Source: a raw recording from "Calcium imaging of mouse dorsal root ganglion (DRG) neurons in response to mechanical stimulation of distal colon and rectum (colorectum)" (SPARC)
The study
The authors image whole DRGs (T12 to S1) ex vivo, still connected to the colorectum, to characterise how colorectal sensory neurons respond to mechanical and chemical stimuli and where they lie.

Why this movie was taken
It is one of many recordings made across ganglia, mice and stimuli, not selected for its content. It shows the L2 DRG of mouse 20200403 (female, 16 weeks, zymosan group). VGLUT2 sensory neurons express GCaMP6f (brighter when calcium rises); only a small share of a ganglion's neurons serve the colon. The stimulus, read from the file name, is probably graded colorectal distension (steps from 15 to 60 mmHg); onset times are not recorded. Top panel: widefield fluorescence, reduced in size. Bottom panel: the same field, aligned, showing each spot's rise over baseline relative to its surroundings (black none, white 4%), lightly smoothed in space and time. It hides whole-field changes; focus shifts, movement or debris can also light it up, and rings or crescents on tissue shifts are probably dust. 175 frames, listed as 0 to 34.8 s, one kept in 12 of 2100, so brief events can be missed. The record's frame rate and pixel size do not fit this file; scale unknown.

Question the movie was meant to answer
Do any neurons in this ganglion change calcium during the recording, and if so, where and when?

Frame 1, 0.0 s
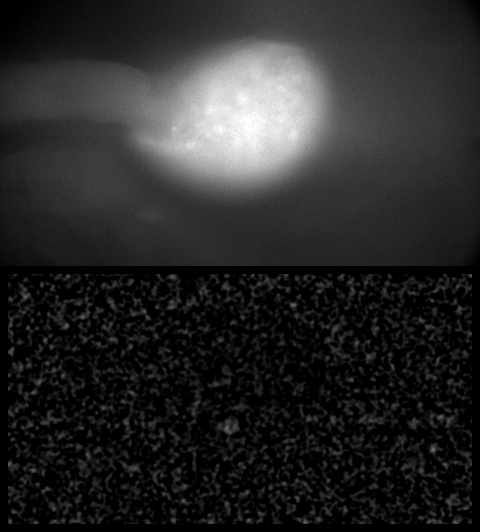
This is a whole L2 dorsal root ganglion, a capsule packed with sensory cell bodies, and the paler trunk leaving one end is a nerve or root carrying their axons. Each neuron is pseudounipolar: one branch runs to a peripheral target, for a few of them the colon, and the other to the spinal cord. Tracing in mice found colorectal neurons in T10 to L1 and L5 to S1 ganglia but none at L3 to L4 [PMC12401814], so L2 may hold very few. Stretch of the colon wall opens mechanically gated channels in the endings, and spikes travel along the axon and can invade the soma. There, voltage-gated calcium channels open and GCaMP6f brightens, so the soma reports firing that began in the gut. Distension, if that is the stimulus, would test which VGLUT2 neurons respond and at what pressure. Zymosan is commonly used to inflame and sensitise colonic afferents, but one recording cannot show that effect.

The ganglion now looks mostly quiet. Its strong glow is resting GCaMP6f fluorescence summed through many layers of neurons, with a few brighter somata distinct in its middle and toward its far end and finer bright points near the trunk. Brighter cells may simply hold more indicator. Against baseline, one faint, roughly soma-sized patch stands out near one long edge of the ganglion. It could be a neuron with slightly raised calcium, spontaneously active or recovering from earlier firing, but a single weak frame cannot exclude focus drift or noise.

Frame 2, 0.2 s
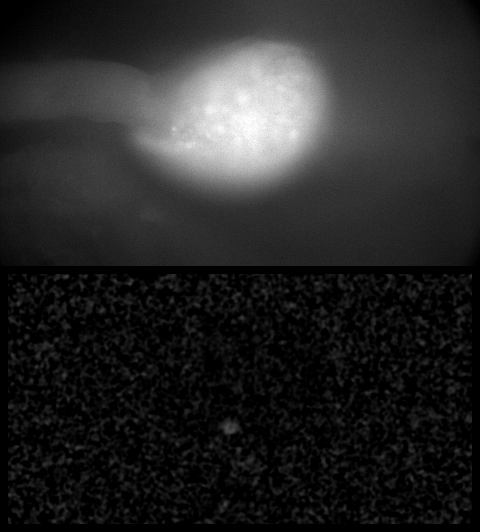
The same soma-sized spot near the ganglion's long edge is still above baseline, in the same place and standing out a little more clearly. Its persistence makes random noise less likely than it seemed at first, although neighbouring frames share some smoothing. If it is a neuron, its cytosolic calcium was probably already raised when recording began. GCaMP6f fluorescence usually takes some hundreds of milliseconds or longer to decay in a soma, as pumps and exchangers clear calcium, so this could be the tail of earlier firing or continuing low-rate activity. A slow focus change over one bright cell would look similar, and nothing links the spot to the colon yet.

No other soma clearly joins it. The fainter patch well beyond the ganglion's edge lies where no cell bodies are expected, so it is not good evidence of a neuron. The ganglion shows no sign of a recruited group of afferents so far.

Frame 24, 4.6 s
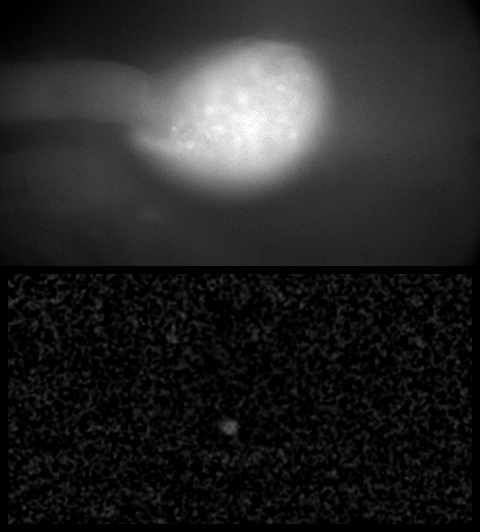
The neuron-like spot near the ganglion's long edge is probably holding its calcium slightly above baseline through ongoing, irregular firing, rather than just recovering from one earlier burst. It weakens by about 1 s, strengthens gradually to a modest peak near 3.8 s, then slips back by 4.6 s without moving. A single decaying transient should only have faded, so the earlier suggestion of a recovery tail now looks less likely on its own. If this is a soma, new calcium entry during sparse spikes could roughly balance clearance by pumps and exchangers, with GCaMP6f blurring the spikes into a slow swell. The change is small, however, and slow focus drift over a fixed bright cell could still produce it.

No other soma joins convincingly, and the faint patch beyond the ganglion has gone, as expected of noise or debris. One cell wavering alone fits spontaneous activity better than a recruited group, though a lone colonic afferent remains possible.

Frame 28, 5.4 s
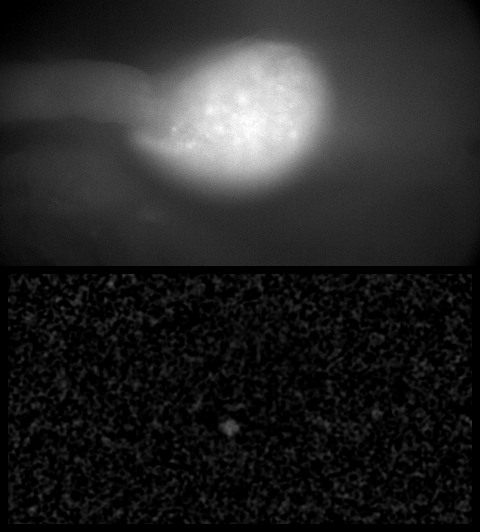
The candidate neuron near the ganglion's long edge does not visibly change its state: its signal stays modestly above baseline from 4.6 to 5.4 s, in the same place and with only frame-to-frame flicker. Without further calcium entry, a GCaMP6f signal in a soma would probably have fallen noticeably over 0.8 s, since in other DRG recordings it is back at baseline within 1 to 2 s [PMC6513768]. The hold therefore fits low-rate firing that balances calcium clearance. A small, fixed focus offset over a bright cell could look equally steady in this interval, but it would not explain the swell to 3.8 s and the fall that came before.

No second soma rises with it. A faint patch in line with the ganglion's far end lies outside the tissue that holds cell bodies, so it is probably noise. Nothing yet suggests that a stimulus has recruited colonic afferents here, although weak responses or cells deep in the ganglion could be missed.

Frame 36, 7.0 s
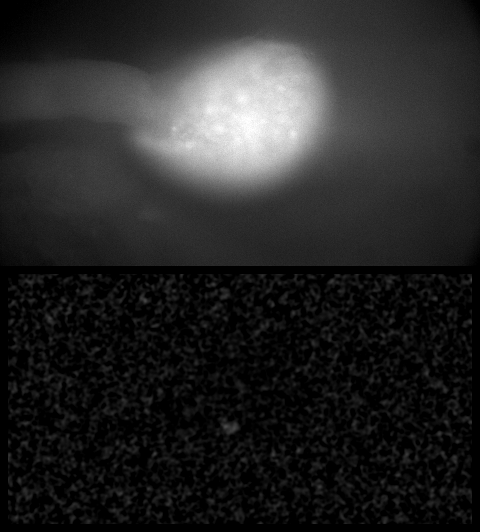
The candidate neuron near the ganglion's long edge is probably admitting slightly less calcium than before, so its level settles lower without returning to baseline. Its signal holds to about 5.8 s, weakens by roughly a third by 6.3 s, then stays faint but present to 7.0 s in the same place. If this is a soma, a dip in firing would let pumps and exchangers pull calcium down until sparse spikes again balance clearance. The whole ganglion shifts very slightly at about 6.1 s, during this same fall, so a small focus change may have contributed to the step.

The widefield view shows no sharply defined soma at that spot, only diffuse glow, and the signal spreads about one and a half times as wide as the ganglion's distinct somata. The source may therefore be a deeper, blurred cell, whose small share of the local light would make its response look weak. No other neuron joins it. If the shift is the gut pulling on the nerve as pressure is applied, that pressure has not recruited any visible colonic afferent so far.

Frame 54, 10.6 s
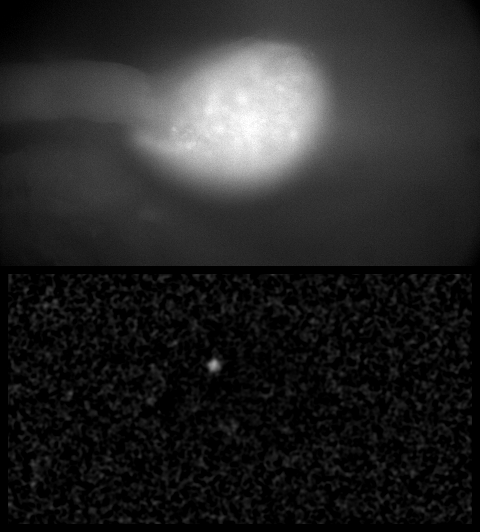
A second neuron has probably begun firing, and its calcium rises much faster than in the first candidate. A compact, soma-sized spot inside the ganglion, on the trunk side of its middle, is absent at 9.4 s, appears by 10.0 s and reaches about 3% above its surroundings by 10.6 s. Spikes invading the soma would do this: voltage-gated channels admit calcium faster than pumps and exchangers remove it, so the GCaMP6f signal builds. The ganglion shifts very slightly at 10.6 s, lighting faint light and dark patches near the trunk, but the neuron's rise is almost complete before that, so movement does not explain it.

The earlier candidate near the long edge rises briefly at about 8 s, roughly halves by 8.4 s, then keeps a weak signal to 10.6 s, so its calcium entry has probably dropped without stopping. The two cells do not change together, which argues against one shared drive. The ganglion lay slightly displaced from about 6.1 to 10.5 s, perhaps because pressure in the gut pulled on the nerve. If so, the second neuron stayed silent for the first 3.5 s or so of that stretch, which is late for a stretch-driven afferent; spontaneous firing is at least as likely.

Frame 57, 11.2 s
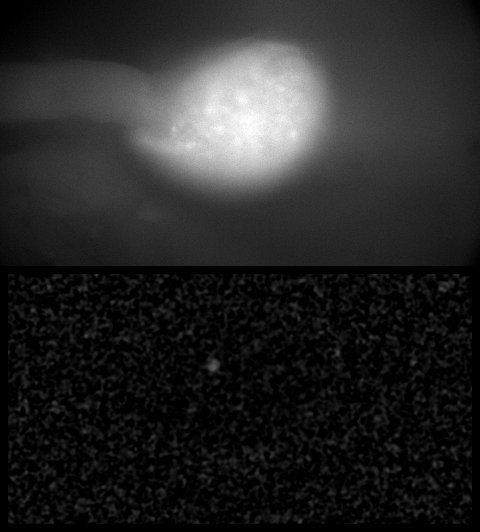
The second neuron has probably stopped firing, or slowed sharply, and its soma is now clearing calcium. Its GCaMP6f signal is near its peak from 10.4 to 10.6 s, dims by 11.0 s and falls to a little over half by 11.2 s without moving. Once spikes no longer open enough voltage-gated channels, pumps, exchangers and uptake into internal stores outpace entry. In other DRG recordings with this indicator, single spikes gave fast rises, usually of more than 3%, that recovered within 1 to 2 s [PMC6513768]. The rise here took some 0.6 to 0.8 s, so a short burst fits better than one spike, and the prompt fall does not suit the sustained discharge of a slowly adapting afferent under held pressure.

The ganglion shifted slightly at 10.6 s and then stayed put, so the fall from 10.8 s happens in still tissue and is not a shift reversing. If that shift marks a release of gut pressure, calcium falls after it, but its rise had begun before. The first candidate fades to a faint trace, and no other soma rises convincingly, so this remains a solitary event, not recruitment of a group.

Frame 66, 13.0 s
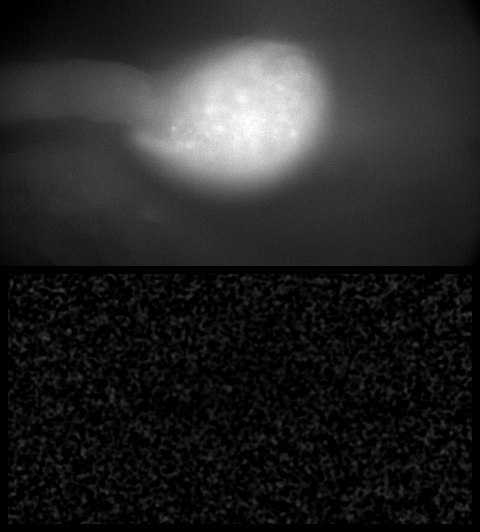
The second neuron has almost finished clearing the calcium from its brief discharge. Its GCaMP6f signal declines more gradually after 11.2 s, remains visible through 11.8 s, is only a trace by 12.4 s and is close to baseline at 13.0 s, always in the same place. A build-up over under a second, then a tail of more than two seconds, is the asymmetry expected when calcium enters during spikes and is removed more slowly by pumps, exchangers and stores, with the indicator's own unbinding adding to the delay. This supports a short burst of spikes as the cause.

The first candidate also sinks into the noise by about 12 s. The ganglion shifts slightly again at 12.4 s and holds its new position, a little farther than in the stretch from about 6.1 to 10.5 s. Such stepwise displacement could be the gut tugging on the nerve as pressure is raised in steps, though nothing here measures pressure. No soma rises with it up to 13.0 s: a colonic afferent excited by a new step of stretch should begin firing about now, and none is seen.

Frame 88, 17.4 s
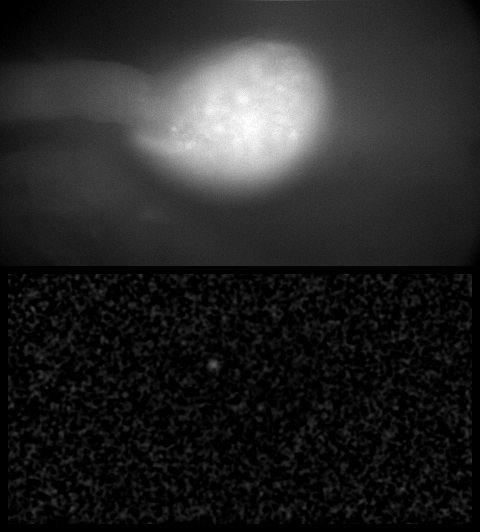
The second neuron has probably fired again. It first gives a small discharge inside the interval, its signal rising from 13.4 s to about 14.2 s, at somewhat over a third of the first event, and gone by about 15.4 s. A stronger signal then returns at the same soma, absent at 16.6 s, starting at 17.0 s and clear at 17.4 s. Fresh spikes would reopen voltage-gated calcium channels and load GCaMP6f faster than pumps and exchangers can empty the cell.

The ganglion lay displaced from 12.4 to about 16.9 s and springs back just as the new rise starts, yet the signal goes on growing in still tissue, so movement alone does not explain it. Graded distension in similar preparations uses 5 s steps [PMC6513768], and this and the earlier stretch of about 4.5 s fit that well, so the displacement probably marks pressure being held. In that reading the neuron fires weakly during the hold and more strongly after release, the opposite of a stretch-driven afferent. Recurring, irregular spontaneous firing fits better, though a release-related response is possible. The first candidate stays at baseline and no other soma clearly joins.

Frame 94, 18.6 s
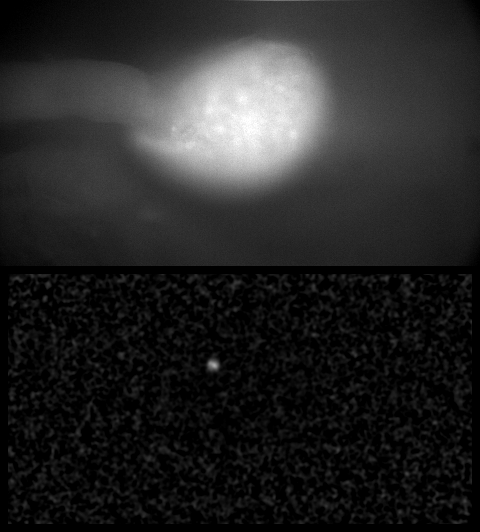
The second neuron is probably firing a longer train than before, because its soma keeps gaining calcium for about 1.5 s. Its GCaMP6f signal, already visible at 17.4 s, roughly doubles by 18.2 to 18.4 s, then changes little to 18.6 s. A single spike should load the cell quickly and then decay. This prolonged climb instead suggests that repeated spikes keep reopening voltage-gated calcium channels, until pumps and exchangers nearly match entry or the firing slows. The peak is about as high as the first one, so the difference lies in how slowly it was reached.

The spot stays compact and fixed, with no dark partner beside it, and the ganglion does not move during the climb, so one soma loading calcium fits better than tissue shift. No other neuron joins. The climb falls between two stretches in which the ganglion is displaced, when gut pressure has probably been released. That does not suit an afferent driven by wall tension; a spontaneous burst, or firing after release, fits better.

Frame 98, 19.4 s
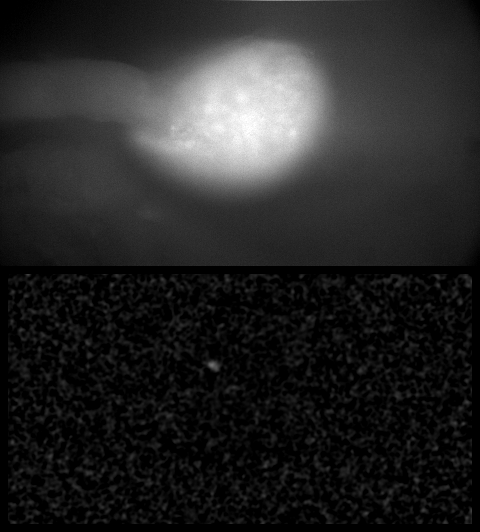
The second neuron has probably slowed or stopped its longer discharge, and calcium clearance now outpaces entry. Its GCaMP6f signal dims from 18.6 s through 19.0 s, then more slowly to somewhat over half its earlier strength at 19.4 s, always at the same soma. After the first event the signal needed about 0.7 s to lose half its strength, so this decline is only modestly slower. A longer train could explain that if it left a larger calcium load for pumps, exchangers and internal stores to remove, or if a few late spikes still admit calcium. The signals are too weak to choose between these.

The ganglion is displaced again at 18.8 s, farther than before, so the gut has probably just been stretched by a higher pressure. The neuron's calcium falls through this onset instead of rising. A distension-driven afferent should do the reverse, as neurons in an L6 recording of the same dataset do, rising with each step and dropping on release. Independent bursting, or firing that follows release, is therefore favoured. No other soma rises, and the first candidate stays at baseline.

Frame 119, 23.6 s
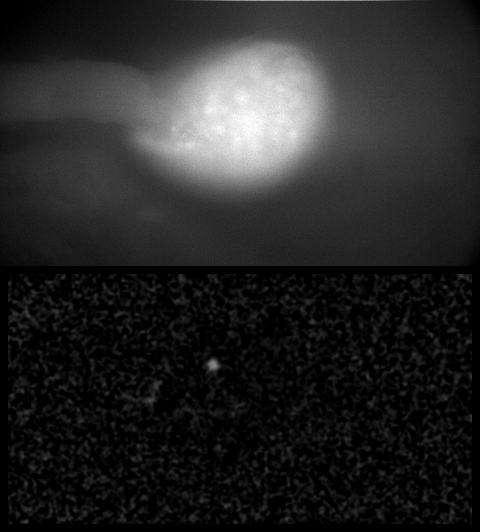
The second neuron has probably begun firing faster again before fully clearing the calcium from its last burst. Its GCaMP6f signal falls to a weak level by 20.0 s, recovers slightly near 20.8 s and is faint at 21.6 s. It then climbs through 22.2 and 22.8 s to a clearly higher level, still rising, at 23.6 s in the same soma. This build-up over about 2 s is slower than the first event's and suggests spikes accumulating at a low or gradually increasing rate, with calcium entry only modestly outpacing clearance.

The ganglion stayed displaced from 18.8 to about 23.5 s, and at 23.6 s it springs back, which produces the streaky patches near the trunk. The neuron's climb began more than a second earlier in still tissue, so the movement did not start it. For most of that hold, when gut pressure was probably up, the neuron was at its weakest, so steady stretch does not seem to drive it; a delayed response is possible but irregular spontaneous firing fits better. A weak, soma-sized patch nearer the ganglion's edge at 20.0 s is gone by 20.8 s; it could be another neuron's brief discharge, but it is too fleeting to show recruitment.

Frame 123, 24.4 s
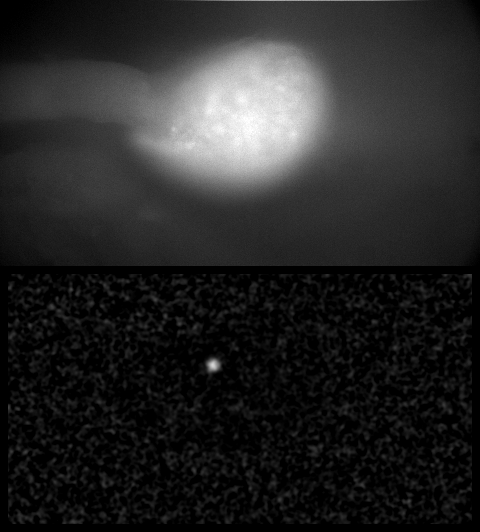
The second neuron is probably still firing, since calcium keeps entering its soma faster than pumps and exchangers can remove it. Its GCaMP6f signal climbs steadily from 23.6 to 24.4 s in the same compact spot, passing the peaks of its earlier events to reach about 4% above its surroundings. The net rise has now lasted well over 2 s, longer than the earlier two climbs, which fits a spike train that continues or quickens. GCaMP6f binds calcium cooperatively, so a modest rise in calcium can brighten it disproportionately, and the spike rate cannot be read from the slope.

The ganglion sprang back at 23.6 s and has been still since, while the soma keeps brightening, so the movement contributed little. The strongest signal so far therefore builds when gut pressure has probably been released, not under growing wall tension. As in the previous gap, firing after release or a long spontaneous burst are the readings left open. No other soma joins, so activity remains confined to one cell.

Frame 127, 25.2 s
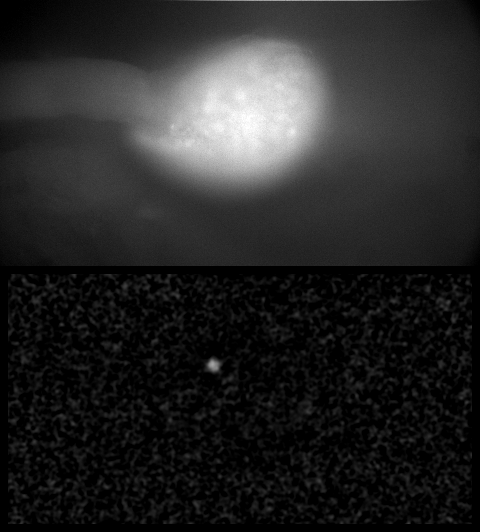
The second neuron has probably slowed its firing, so pumps, exchangers and internal stores now remove calcium slightly faster than it enters. Its GCaMP6f signal is at its maximum at 24.4 to 24.6 s, then dims to roughly three quarters of that by 25.2 s, in the same compact soma. The decline starts while the ganglion is still, so it is not caused by movement. Its pace over these 0.6 s is a little gentler than after the first event, which suggests either that some spikes still admit calcium or that the longer train left a larger load to clear. There is no long plateau to support a maintained discharge.

At 25.2 s the ganglion is displaced again, by the largest amount so far, so a higher gut pressure has probably just been applied. The neuron's calcium goes on falling through it, as it did at the previous onset. A very weak patch near a bright soma toward the ganglion's far end appears by 25.2 s, but it barely exceeds the flicker and could be the movement of that cell. Activity remains convincing in one neuron only.

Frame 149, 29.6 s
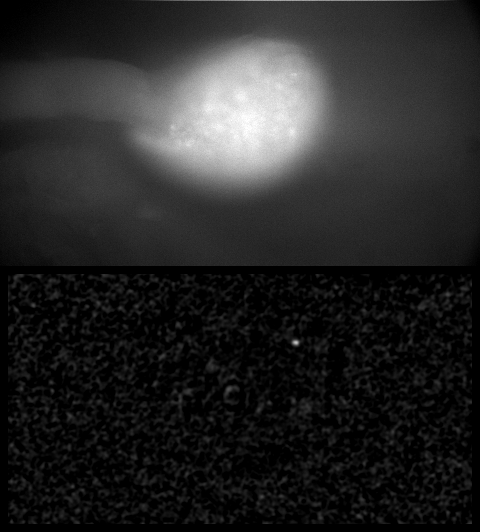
The second neuron has probably let its discharge wind down gradually, keeping some calcium entry going while pumps, exchangers and stores empty the soma. Its GCaMP6f signal changes little from 26.0 to 26.6 s, weakens by 27.4 s and is only a trace at 29.6 s. The first event faded within about 2.5 s of its peak, so this tail of roughly 5 s suggests sparse late spikes, or a larger load returning slowly from mitochondria. The ganglion is held at its largest displacement throughout, probably under the highest pressure, yet the neuron only declines, which argues against a slowly adapting stretch response. No other soma rises during the hold.

A new spot near the ganglion's far end, absent at 28.8 s, is bright at 29.6 s. The ganglion is not shifting as it appears, and the ring artefacts present since the displacement began do not change with it, so movement did not create it. A small superficial cell may have brightened, but the spot is only about half as wide as the second neuron's signal, so a bright particle landing on the capsule is a serious alternative. Recruitment is unproven.

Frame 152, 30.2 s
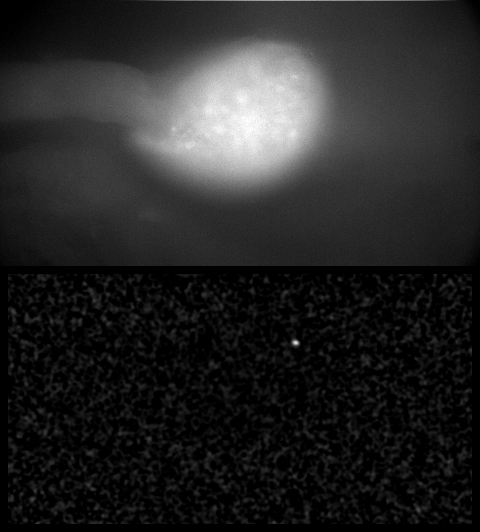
The small source near the ganglion's far end keeps a raised signal, but it cannot yet be called a neuron. It strengthens slightly from 29.6 to 29.8 s, then stays near that level to 30.2 s. The ganglion springs back at 30.0 s, removing the ring and crescent artefacts, and the source moves with the tissue without weakening. It therefore sits on or in the ganglion and is not a product of the displacement. In a cell, spikes admitting calcium about as fast as pumps and exchangers clear it would hold such a level; a particle lodged on the capsule would also stay bright. A decay like the second neuron's would favour a cell.

The second neuron keeps only a trace of its last signal. It does not rise again as the ganglion returns, although its two earlier large events grew while the ganglion lay in this returned position. Release of gut pressure, if that is what the return marks, therefore does not reliably excite it, which makes irregular spontaneous firing the better reading.

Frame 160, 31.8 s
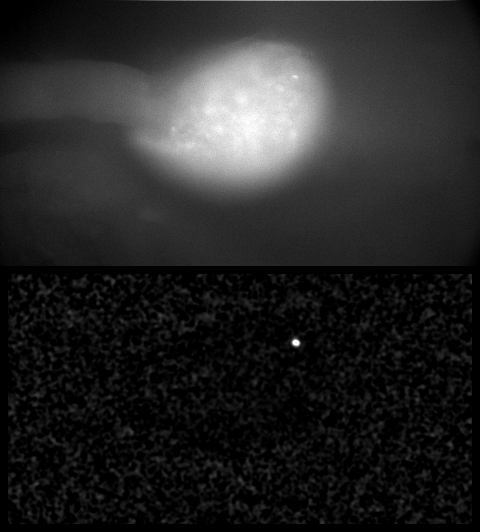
The small source near the ganglion's far end brightens further, and whether it is a cell gaining calcium stays open. Its signal changes little to about 30.6 s, then climbs through 31.0 and 31.2 s to roughly twice its earlier strength by 31.8 s, about 10% above its surroundings. The activity map tops out at 4%, but the widefield view shows this rise directly. The point keeps the same small, elongated shape while its light grows, and nearby structures do not sharpen by a comparable amount, which argues against a general refocus. Continued spiking could load a cell this way.

Against a neuron, the point is only about half as wide as the ganglion's distinct somata and has been brightening for nearly 3 s without any decay. A small cell, a bright process near the surface or a particle gathering on the capsule would all fit. The rise comes mostly after the ganglion has returned to its resting position, so it is not a response to held distension. The second neuron fades close to baseline and no other soma joins, so group recruitment by distension is still not shown.

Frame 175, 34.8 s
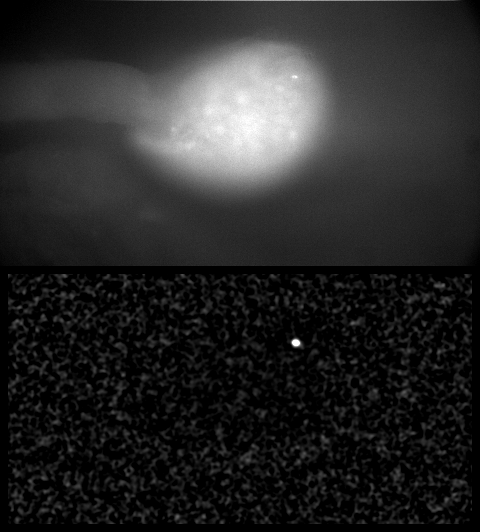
The small source near the ganglion's far end gives no sign of recovery before the recording ends. The activity map stays at its 4% ceiling, but in the widefield view the source dips slightly near 32.4 s and then climbs to about 14% above its surroundings at 34.8 s, so it is still brightening. If it is a cell, calcium entry must still exceed clearance more than 5 s after it appeared, as in very strong firing or calcium overload of a damaged cell. The uneven rise is not that of an object that has simply settled, but a particle still gathering or turning on the capsule could look the same. It remains a tiny, sharp, elongated point, smaller than the distinct somata, so neuron and debris both remain open.

The second neuron and the first candidate stay at baseline, and no other soma rises. The best evidence for calcium change is therefore the second neuron's repeated episodes between about 10 and 29 s. The ganglion's own displacements suggest when pressure was held, and neither that neuron's activity nor the late source follows those holds as a colonic stretch afferent would.

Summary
Colonic sensory neurons have their cell bodies in DRGs. Stretch opens mechanically gated channels in their endings, spikes travel along the axon, and those invading the soma open calcium channels, so GCaMP6f brightens. Pumps, exchangers and stores then clear the calcium.

Most of this ganglion stayed quiet, with three local sources active at largely different times. A weak, blurred, roughly soma-sized source near one long edge was above baseline from the start, peaked near 3.8 s, rose briefly at about 8 s and was gone by about 12 s. A second source on the trunk side of the middle, most probably a neuron, rose from 9.8 s, peaked at 10.4 to 10.6 s at about 3% and was near baseline by 13.0 s. It gave a small event near 14.2 s, rose again from 17.0 s to a peak near 18.4 s, and again from about 22 s to about 4% near 24.5 s, leaving a trace at 29.6 s. A third, tiny source near the far end appeared at about 29.2 s and was still brightening, to about 14%, at 34.8 s. No group was recruited together.

The whole ganglion was displaced in four steps of increasing size, at about 6.1 to 10.5, 12.4 to 16.9, 18.8 to 23.5 and 25.2 to 29.9 s. Graded distension in similar preparations uses steps of 5 s [PMC6513768], so these probably mark the held pressures, with the gut tugging on the nerve.

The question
Partly. One neuron very probably changed its calcium: the second source rose and fell in one fixed, compact place around 10 to 13, 13.4 to 15.4, 17 to 20 and 22 to 29 s (frames at 10.6, 14.2, 18.6 and 24.4 s, with quiet frames at 13.0 and 16.6 s). The changes ran on while the tissue was still, so movement does not explain them. The first source (0.0 to about 12 s) is a weaker candidate, as slow focus drift could mimic it. The last is uncertain: it never decayed and looks like a small, sharp point, so debris is a real alternative. Nothing here shows that these sources serve the colon. The second neuron's larger peaks fell at the end of a displacement or between displacements, and its calcium fell as the third and fourth began. In an L6 recording of the same dataset, responding neurons instead rose with each step and dropped on release. Deep or brief responses could be missed, and L2 may hold few colonic neurons: tracing found them at T10 to L1 and L5 to S1 but not L3 to L4 [PMC12401814].

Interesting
1. The second neuron's three larger episodes lengthened: calcium built up for under 1 s, then about 1.5 s, then over 2 s, and the last decay was slowest. Its peaks came at or after the end of a probable pressure step, but nothing followed the fourth. Irregular spontaneous bursting fits best, and a release-related response is possible. I am fairly sure of the pattern and unsure of the cause. Synchronised pressure recording, repeats without distension and silencing the colonic nerve would separate these.

2. The first source faded mostly before the second began. It may be a tonically active neuron falling silent, perhaps a deeper one blurred by overlying tissue. Confidence is low, because focus drift could produce it. Longer pre-stimulus recording, optical sectioning and sodium-channel block would test it.

3. The late source moved with the tissue and kept brightening without visible decay, at constant small size. It could be a small cell firing persistently or overloaded with calcium, but a particle on the capsule fits its sharp point at least as well. Imaging beyond 34.8 s, a focal stack, calcium-independent excitation and a final potassium depolarisation would help distinguish them.

